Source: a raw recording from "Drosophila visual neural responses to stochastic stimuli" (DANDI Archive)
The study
The authors alter ion channel expression in single cell types of the fly's motion-detection circuit and ask how the timing of excitatory and inhibitory inputs to the direction-selective T4 and T5 cells relates to speed tuning. Mi1 is a medulla neuron that excites T4.

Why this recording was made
It is one of many, from control and manipulated flies, collected to measure responses of identified neurons to visual stimuli; the clip was not chosen for its content and may be uneventful. It shows Mi1 neurons in the optic lobe of a living female fly overexpressing the potassium channel slowpoke in Mi1, by two-photon imaging (930 nm excitation). GCaMP6f brightens as calcium rises. One fluorescence panel; 195 frames, each averaging 4 raw frames (4741-5520 of 10105), about 0.31 s apart, 0 to 59.69 s, assuming 13 Hz (the series header says 3 Hz, taken to be an error). Stimulus identity and times are not stored; scale is not recorded; orientation may be rotated or mirrored. Frames appear already motion-corrected, so jumps or black margins can occur; 1 px smoothing, fixed contrast, no bleaching correction. Horizontal stripes or uniform flicker are probably stray stimulus light. Averaging hides fast changes. No label identifies individual structures.

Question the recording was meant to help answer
How, if at all, does calcium fluorescence in these Mi1 neurons vary over time during a visual-stimulus session, and where?

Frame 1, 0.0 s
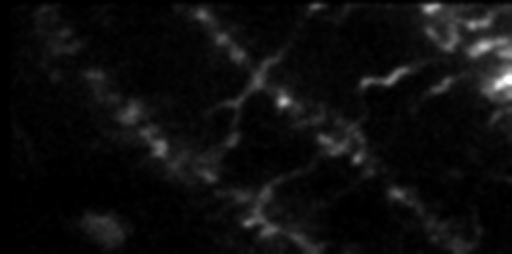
Mi1 neurons carry the brightness-increase (ON) signal through the fly's medulla, roughly one per visual column. In other work, L1, a target of the photoreceptors, releases glutamate that inhibits Mi1. Light silences L1, so Mi1 depolarises, calcium enters, and its terminals release acetylcholine onto T4 dendrites in layer M10. The sign change does not rest on that synapse alone: Mi1 keeps its ON responses when it alone loses the glutamate-gated chloride channel, and GABA receptors contribute (PMC6845231). Mi1 typically arborises in M1, M5 and M9–M10, linked by a thin axon.

These flies overexpress slowpoke, a calcium-activated potassium channel. Its outward current should oppose depolarisation and might shorten or shrink Mi1 responses, changing the timing of T4's excitation. GCaMP6f reports the calcium side of this, but slowly, and the averaging blurs it further.

Here the neurons form two beaded, roughly parallel bands, probably synaptic arbors of neighbouring columns in two medulla layers. Branched neurites run across the space between them, as layer-linking processes would, though their identity is unconfirmed. Short winding neurites and a very bright patch crowd one edge, perhaps closer to another layer or to the cell-body fibres; the dim rounded body beyond the outer band cannot be identified.

Brightness differs greatly among these parts, but one frame cannot separate calcium from indicator amount or focus, so this is a baseline, not evidence of a response.

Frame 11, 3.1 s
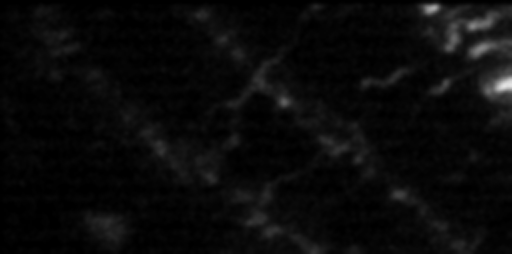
Mi1 calcium probably falls late in this interval, and it does so as the visual display changes. Until 2.2 s the arbors of both layers and the neurites between them fluctuate around a high level. Faint stripes of display light then appear at 2.2–2.5 s, and the arbors start to dim at once, losing about 40% of their signal by 3.1 s, so most beads of the outer band are barely above background. Such a widespread fall would fit many columns losing ON excitation together, for example as L1 resumes inhibiting Mi1, with GCaMP6f's slow decay stretching the decline. Extra slowpoke could speed repolarisation, but without a control fly this clip cannot show that.

Movement is the main rival: one arm of a U-shaped neurite near the bright patch fades, and did so briefly at 0.6 s too. The patch itself stays bright and the rounded body dims less than the arbors, which argues against a purely uniform loss of light. The stripes show that the display changed, but not whether it became darker, brighter or more variable, and one coincidence does not yet establish a response.

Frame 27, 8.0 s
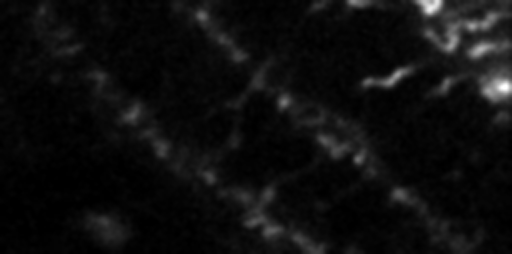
The Mi1 arbors stay dim in both layers for as long as the display stripes last, about five seconds, and brighten when the stripes vanish near 7 s. This strengthens the case for a display-linked calcium change: low ON drive while the stripes are present, renewed drive reaching many columns afterwards. The arbors waver at a low level from 3.4 s, reach their lowest point at 6.5 s, then roughly double by 8.0 s.

Movement is superimposed on this. Of the two winding neurites near the bright patch, one is mostly faint from 4.6 to 6.5 s while the other is strong; the first then brightens abruptly at 6.8 s, before the arbors have clearly recovered. The second arm of the U-shaped neurite returns by 4.6 s, the patch changes outline, and the crossing neurite's stretch beyond the arbor band is missing at 8.0 s. Separate calcium signals would not easily change these shapes; brain movement, perhaps from muscle or gut, explains them better.

Both causes therefore seem to act: movement selects which neurites are in view, while the shared low level of the two arbor layers follows the display. Any slowpoke effect stays untested.

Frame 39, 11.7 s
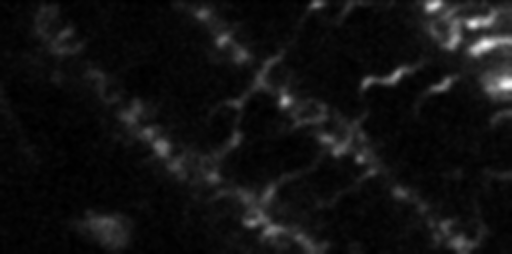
Mi1 calcium probably stays high across many columns, while the brain shifts back and forth through the imaging plane. The rise that began as the stripes vanished is complete by 8.3 s, and both arbor layers then hold a steady bright level to 11.7 s, with no stripes present. A sustained plateau is plausible for Mi1: in other flies, its GCaMP6f signal during 5 s light flashes rises and settles to a plateau within 2 s (PMC6845231).

Movement decides which neurites appear within this bright period. At 8.6 to 9.2 s the neurite crossing the arbor band shows its full length beyond it, a ring-like arbor and a second linking neurite appear, and the rounded body brightens. By 9.8 s these fade together while another linking neurite and the first winding neurite strengthen; by 11.7 s much of the earlier set is back. Separate calcium signals would hardly switch whole lengths of unrelated neurites in step. Muscle or gut movement could cause such drift, though nothing here identifies the source.

The neurite that vanished at 8.0 s was therefore out of focus, not altered. Its path through both layers supports a columnar, layer-linking process, possibly an Mi1 axon.

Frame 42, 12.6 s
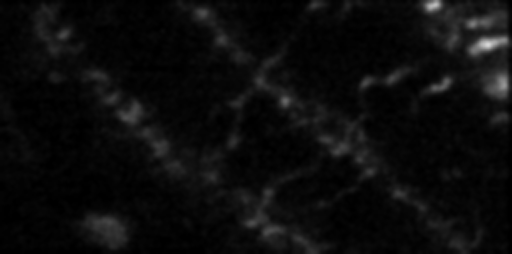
Mi1 calcium probably falls again as the display changes: stripes return at about 12.0 s, ten seconds after they first appeared, and both arbor layers lose about a quarter to a third of their signal by 12.6 s. The crossing neurite, the bright bead beside it and the first winding neurite dim too, while the rounded body hardly changes, so the excitation light has not simply weakened. Repetition of the same pairing, with both layers involved, makes returning L1 inhibition or another loss of ON drive more plausible than chance refocusing.

The fly's brain is also moving. The second winding neurite persists while the first fades, and the outer layer gains distinct beads along one stretch as its far stretch keeps dimming. A dark margin at 12.6 s shows that motion correction shifted this frame, independent support for sideways movement. Sideways shift alone would not fade neurites selectively, so some change of depth or tilt is likely as well.

Movement can account for the uneven gains and losses, but not for why the shared dimming starts with the stripes twice in a row.

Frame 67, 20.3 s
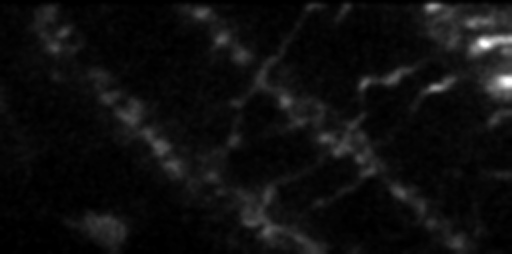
Mi1 calcium goes through a second full cycle of low and high, in step with the display. Both arbor layers stay weak while the stripes last, faintest around 15 to 17 s. The stripes vanish at 17.2 s; the arbors then climb to their earlier bright level by about 18.8 s and hold it to 20.3 s. Restored ON drive, with L1 inhibition lifted across many columns, would produce this. The return to the same level with nearly the same bead pattern means the neurons were neither bleached nor lastingly altered.

The brain moves during the same cycle. The crossing neurite and first winding neurite almost vanish while the second persists; the curved neurite beside the bright patch stays strong as its neighbours fade. The rounded body also loses about a third of its signal before recovering, so part of the arbor dimming may come from focus or from light shared across the field. At 16.0 s single beads and both winding neurites brighten briefly, which local refocusing could do.

The display's content is unknown, so the change cannot be called a response to light increase specifically. Without a control fly, no slowpoke effect can be assigned.

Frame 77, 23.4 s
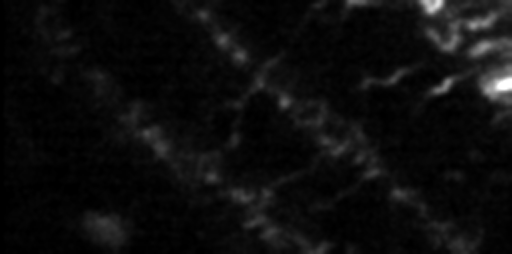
Mi1 calcium probably stays high until the display changes again, then falls. Both arbor layers hold steady to 22.5 s; stripes reappear at 22.2 s, again ten seconds after their last onset, and the dimming that follows is strongest in the outer layer. The crossing neurite has faded by 23.4 s too. A third pairing in the same order supports a loss of ON drive across many columns, with GCaMP6f's decay spreading the fall over a second or two.

The fly's brain keeps drifting through the imaging plane meanwhile. Beside the bright patch, the U-shaped neurite emerges from a haze at 21.2 s and shows both arms by 23.4 s, while the curved neurite fades after 20.9 s. The first winding neurite peaks at 21.2 s, then weakens as its neighbour holds. Calcium could brighten a neurite already in view, but it would hardly unveil one shape while erasing another. The uneven dimming of the two layers, including brief gains by some inner beads, probably reflects this drift.

One inner-layer bead beside the crossing neurite's branch point stands out from 21.2 s. Local calcium entry is possible, but it appears as the tissue refocuses, so I would not call it a separate response.

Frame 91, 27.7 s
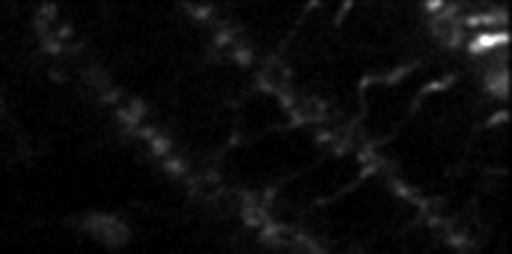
Mi1 calcium probably stays low through the third striped period and starts to rise at its end, just as the brain shifts abruptly. Both arbor layers are at about half their bright level from 24 to 26 s, with only small flickers, then brighten from 27.1 to 27.7 s as the stripes vanish. Renewed ON drive fits the shared rise, though here refocusing clearly adds to it.

The shift is unmistakable. Between 27.1 and 27.7 s the bright patch gives way to haze, the U-shaped neurite blurs and a brilliant short neurite appears beside them. A dark margin also shows that motion correction moved this frame. Calcium could not replace structures this way. Movement starting near a change of display could mean that the fly itself reacts to it, which would make movement and calcium hard to separate at this moment.

The new plane reveals wiring: both winding neurites now extend toward the arbor band nearer the patch, and other processes link the two bands. This strengthens the columnar reading, with the winding neurites probably continuing as Mi1 axons. My "inner" and "outer" were only labels; if the patch lies toward the cell bodies, the nearer band is actually the more distal layer.

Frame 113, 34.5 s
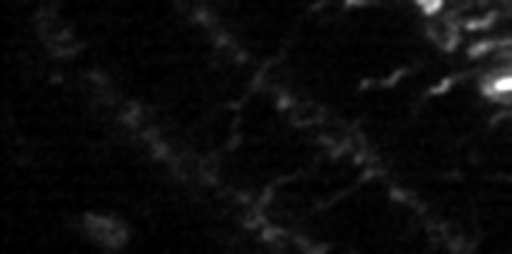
Mi1 calcium completes its rise, stays high for about four seconds and falls again with the display. Both arbor layers are bright from 28.3 s and sag slightly after 31 s. Stripes return at 32.0–32.3 s, and the arbors then weaken to about two-thirds of their bright level by 34.5 s. The rounded body holds its signal through the first part of this fall and the patch brightens, so weaker excitation light cannot explain it. This is the fourth dimming that begins with the stripes, again ten seconds after the last, so lower Mi1 calcium, as renewed L1 inhibition could cause, is the likelier reading.

The fly's brain meanwhile rocks between a few recurring positions, so the abrupt shift at 27.7 s was one swing rather than a lasting change. By 28.9 s the bright patch has returned. The crossing neurite is clearest at 29.8 s, and a ring-like arbor beside it at 31.1 s. By 32.3 s the 27.7 s view largely recurs, with both winding neurites again reaching toward the arbor band.

Around the patch the 34.5 s view resembles that at 28.9 s, yet the arbors are much dimmer, which focus alone would not predict. A small tilt remains possible, as a linking neurite is sharper now.

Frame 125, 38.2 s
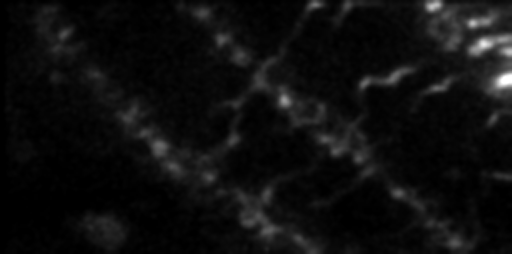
Mi1 calcium probably stays low while the stripes last and rises when they end, now for the fourth time. From 34.5 to 36.9 s the beads weaken further and the crossing neurite almost disappears, while the processes near the bright patch largely keep their shapes; that steadiness favours low calcium, as L1 inhibition would produce. The stripes fade out at about 37 s, and by 38.2 s both arbor layers have nearly doubled.

Some of that recovery is movement. Between 36.9 and 38.2 s the arbors, crossing neurite, first winding neurite and ring-like arbor strengthen together, just as the second winding neurite thins and changes shape and the patch's halo shrinks. Renewed ON drive would brighten the arbors but would not reshape these other structures. The rounded body, which had dimmed by 36.9 s, recovers only partly while the arbors double, so a general gain of light is not enough.

The rise takes little more than a second in both layers and follows the display as before. That repeatability supports a calcium response in many columns with refocusing added to it, rather than refocusing alone.

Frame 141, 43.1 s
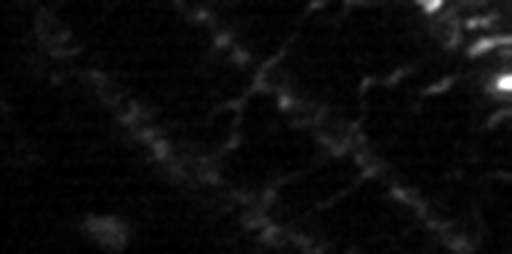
The Mi1 arbors in both layers stay bright for about four seconds, then dim together by 43.1 s, and falling calcium is the likely cause. Stripes return at 42.2 s, on the same ten-second schedule as before, and the dimming follows immediately; it is the fifth to start this way. Until 42.2 s small tilts continue: a linking neurite and its arbor sharpen at 39.1 s, then soften, while the curved neurite near the bright patch becomes clearer. Between 42.2 and 43.1 s, however, the crossing neurite, linking neurites and both winding neurites weaken while largely keeping their outlines. The rounded body does not dim, so the excitation light has not simply dropped. Returning L1 inhibition could lower Mi1 calcium across columns this way.

Movement still contributes: the patch's halo shrinks, and the first winding neurite fades more than its neighbour even as its stretch toward the arbor band remains visible. A response to the display is now well supported by its regular timing, but whether the striped periods are darker, or differ in contrast or flicker, cannot be told.

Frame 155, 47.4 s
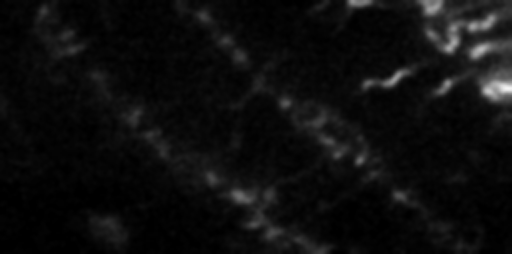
Mi1 calcium probably stays low until the stripes disappear and then turns upward at once. The arbors are at about half their bright level from 44.9 to 46.8 s. At 47.4 s, the first frame without stripes, the outer layer gains about 40% within a third of a second and beads in both layers become distinct. Renewed ON drive, with L1 inhibition lifted, could raise Mi1 calcium in just this way, and it is the fifth rise to follow the end of the stripes.

The brain also moves slowly through the imaging plane. During the dim period the first winding neurite loses its stretch toward the arbor band, the bright patch broadens and the U-shaped neurite emerges. From 47.1 to 47.4 s the first winding neurite brightens sharply along its existing outline, yet the crossing neurite stays almost invisible and the second winding neurite barely changes.

These unequal changes mean that focus, differences between columns or both shape what each neurite shows. They do not argue against the rise shared by the two arbor layers, which follows the display.

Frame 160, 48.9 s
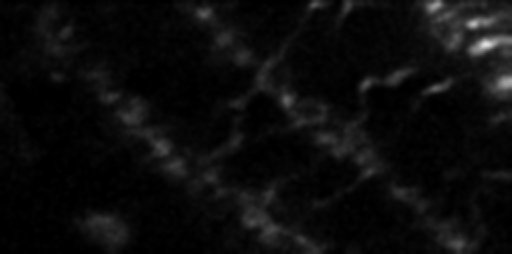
Mi1 calcium keeps its new, higher level after the stripes ended, while the fly's brain tilts through the imaging plane again. Both arbor layers stay well above their striped-period level from 47.4 to 48.9 s, in line with sustained ON drive. The first step leaves more room for calcium than the second. Between 47.4 and 47.7 s the crossing neurite strengthens between the two Mi1 layers, and the bead beside its branch point nearly doubles, while the U-shaped and winding neurites keep their outlines. If these belong to one cell, the general rise could light them together. However, a second linking neurite also sharpens and a bright bead in the layer farther from the patch fades, so local refocusing contributes. The bead at the branch point also stood out during refocusing at 21.2 s.

From 48.3 s movement clearly dominates. The U-shaped neurite dissolves, the patch shrinks and the curved neurite beside it strengthens. The first winding neurite's bright stretch dims even as its extension toward the arbors appears, and the crossing neurite regains its length beyond the band. Calcium alone would not exchange whole structures this way.

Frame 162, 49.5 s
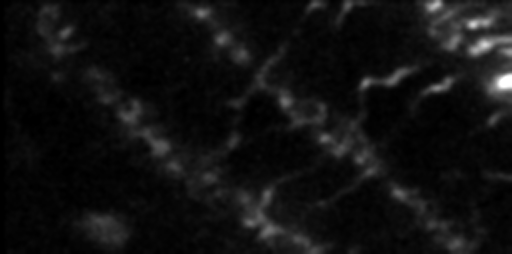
The brain probably continues tilting into the recurring position seen at 27.7 and 32.3 s, bringing several Mi1 processes into focus together while Mi1 calcium is already high. Both winding neurites brighten over about half a second, the first with its extension toward the arbor band. One linking neurite between the two layers becomes traceable for much of its length, and beads in both layers grow more distinct. A short neurite near the bright patch sharpens, and the patch itself intensifies.

Renewed ON drive began when the stripes ended at 47.4 s, so the last part of that rise may still add to this gain. Much of it is probably not calcium, however. The rounded body and the haze between the bands brighten as well, the body by about a fifth, which a shared change of focus or collected light would do. The crossing neurite's stretch beyond the band dips at 49.2 s and then returns while its neighbours gain steadily, again pointing to tilt. No new change of the display accompanies the step. A calcium rise in the winding neurites, whose outlines largely persist, cannot be excluded.

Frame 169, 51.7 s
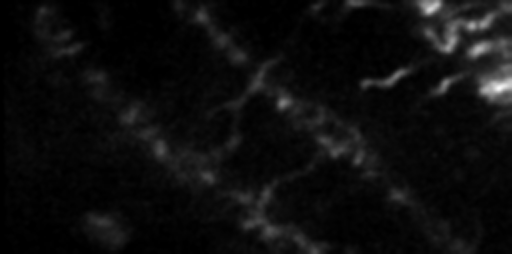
The brain probably rocks out of the 49.5 s position, back into it and out again within about two seconds, faster than most earlier drifts, while Mi1 stays in its bright, stripe-free state. By 50.5 s the first winding neurite has nearly lost its extension toward the arbor band, the second has shortened and a side branch of the crossing neurite has lengthened. Much of the earlier view returns at 51.1 s. By 51.7 s the branch is clear again, the U-shaped neurite sharpens, the patch broadens and one linking neurite almost vanishes. Calcium would not restore and remove these structures together.

Similar positions allow a rough comparison. The first winding neurite is dimmer at 51.1 s than at 49.5 s, while nearby Mi1 beads change less, so a local calcium fall is possible. However, it is sharp again at 51.7 s, after refocusing. Both arbor layers dim somewhat by then, but the rounded body loses even more, about a third, and the display has not changed, so this need not mean lost ON drive. Such swings, of roughly a fifth of the arbor signal, show how much movement alone can add within one display state.

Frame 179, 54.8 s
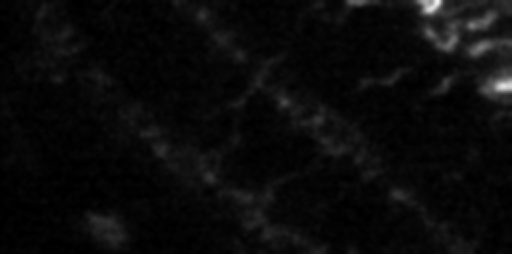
Mi1 calcium probably falls for the sixth time as the display changes, with one brief focus-driven interruption. Stripes return from 52.3 s, ten seconds after their last onset, and the arbors are already weakening at 52.6 s. They fade on to 54.8 s, when both layers stand at roughly 60% of their level at 52.0 s. Returning L1 inhibition, or another loss of ON drive, would produce this shared decline.

At 53.2 s beads in both arbor layers, the crossing and linking neurites and above all the first winding neurite brighten within one frame, then fall back. On its own this looks like a short ON response, but it comes early in a striped period, when Mi1 signal has otherwise fallen, and the winding neurite doubles while the arbors gain only about a fifth. The same neurites were also sharp together at 10.2 and 39.1 s, so a brief return to that plane is the simpler explanation.

Movement goes on: the U-shaped neurite regains an arm as the arbors fade, and the second winding neurite hardly joins the brief peak. The rounded body dims by about a third by 54.2 s, so some of the decline may also come from focus.

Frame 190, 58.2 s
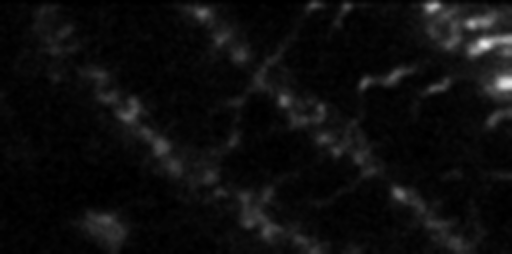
Mi1 calcium probably stays low through the sixth striped period and rises again as it ends. Both arbor layers remain at about half their bright level to 57.2 s. The stripes then vanish at 57.5 s, and within about a third of a second the beads of both layers brighten by almost half, holding to 58.2 s. The same order of events, display change first and arbors just after, fits renewed ON drive reaching many columns.

The brain makes another slow swing through the imaging plane at the same time, bringing first one set of Mi1 processes into focus and then another. By 56.0 s the second winding neurite has brightened and lengthened at both ends and the patch has broadened, while the first winding neurite is faint. By 58.2 s this has reversed: the first winding neurite and the crossing neurite's full length strengthen, the U-shaped neurite dissolves into haze and the patch shrinks. Calcium could not produce this exchange of shapes, so refocusing adds to the late rise.

The small further dimming between 56.0 and 56.6 s falls inside the low period and marks no new event.

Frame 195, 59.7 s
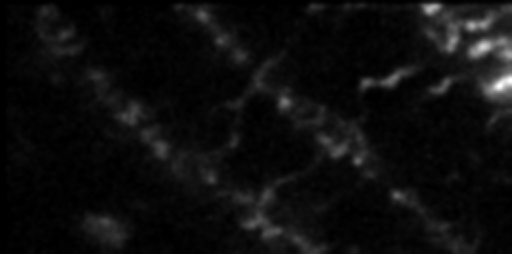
Mi1 calcium probably remains high in the stripe-free period while the brain tilts once more, exchanging one set of Mi1 processes for another. Between 58.5 and 58.8 s one linking neurite between the two layers fades as its neighbour becomes traceable right into its arbor in the layer farther from the patch. The crossing neurite's branch point sharpens by 59.1 s. The first winding neurite brightens along a steady outline to 59.1 s, then drops within one frame. Its neighbour dims during the rise and the U-shaped neurite partly re-forms, so refocusing is the simplest explanation. Both arbor layers end a little below their peak, as does the rounded body, but still well above their striped-period level.

Across the minute, fluorescence in both layers alternated about every five seconds between a low level while display stripes were present and a level roughly 1.6 to 1.7 times higher while they were absent, six times over. Movement shaped which neurites were seen and added faster swings, but comparable views were dimmer whenever the stripes were present. A calcium response to the display is therefore the best reading. Its polarity, and slowpoke's effect on it, remain untested.

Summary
In other work, light silences L1 and lifts its inhibition of Mi1, so Mi1 depolarises, calcium enters, and its terminals excite T4; GABA receptors in the circuit also help set this ON response (PMC6845231). Extra slowpoke should oppose that depolarisation. Here, beaded Mi1 arbors form two bands, probably medulla layers, and neurites between them look like columnar axons.

GCaMP6f signal in both bands alternated between two levels with a 10 s period. It was high at about 0–2, 8–12, 18–22, 28–32, 38–42, 48–52 and after 58 s, and low in the five seconds between. The change followed the visual display: faint stripes of stray stimulus light came on near 2, 12, 22, 32, 42 and 52 s and went off about five seconds later, and the arbors dimmed when they came and brightened when they went, in all six cycles. The rise was about half complete in 0.5 s and nearly complete in 1.5 s, then largely held; the fall took two to three seconds. The bright level hardly changed over the minute, so bleaching was slight.

The brain also rocked through the imaging plane. Whole neurites appeared and vanished in exchange, which calcium could hardly cause, and similar views recurred.

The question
The movie answers most of it: yes, fluorescence varied strongly, in step with the display. Both arbor layers were about 1.6 to 1.7 times brighter without stripes than with them once settled. The crossing neurite and the first winding neurite changed more, over twofold. The second winding neurite, the U-shaped neurite and the bright patch followed the display little or not at all, and the rounded body only weakly.

Calcium is the most likely cause. When frames with a similar view of the neurites near the patch are compared, the arbors are still about 1.5 to 1.7 times brighter without stripes, in every pair. A second recording of this fly and one from another slowpoke fly show the same alternation, but a third slowpoke fly shows the stripes without a clear arbor rhythm. Movement still affects single frames, as at 27.7 and 53.2 s, and may itself partly follow the display.

What the display showed is not stored. The background was no brighter with stripes, so they do not reveal which half was lighter, more contrasted or flickering. Slowpoke's effect cannot be judged: the control recording examined has no such alternation to compare.

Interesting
1. Mi1 signal was lower, not higher, while the stripes were present. The stripe-free half may be brighter, giving sustained ON drive, or the striped half may be a flickering stimulus that lowers average Mi1 calcium. I am confident of the timing, not of the meaning. The stored stimulus sequence, or steady light steps against flicker in the same fly, would decide.

2. Two neighbouring winding neurites behaved differently: one followed the display more than twofold, the other hardly at all. Their columns might view different parts of the scene, or opposite focus shifts might hide a response in one. My confidence is low. Volumetric imaging with a calcium-insensitive red marker in Mi1, and local flashes to map receptive fields, would separate these.

3. The high level lasted as long as the stripes were absent, without a clear early peak. In other flies, Mi1 GCaMP6f during 5 s flashes peaks and then settles to a plateau within 2 s (PMC6845231). Extra slowpoke, frame averaging, movement or a different stimulus could each explain the difference. The sustained level is clear; its cause is not. Control flies shown the same sequence would test it.

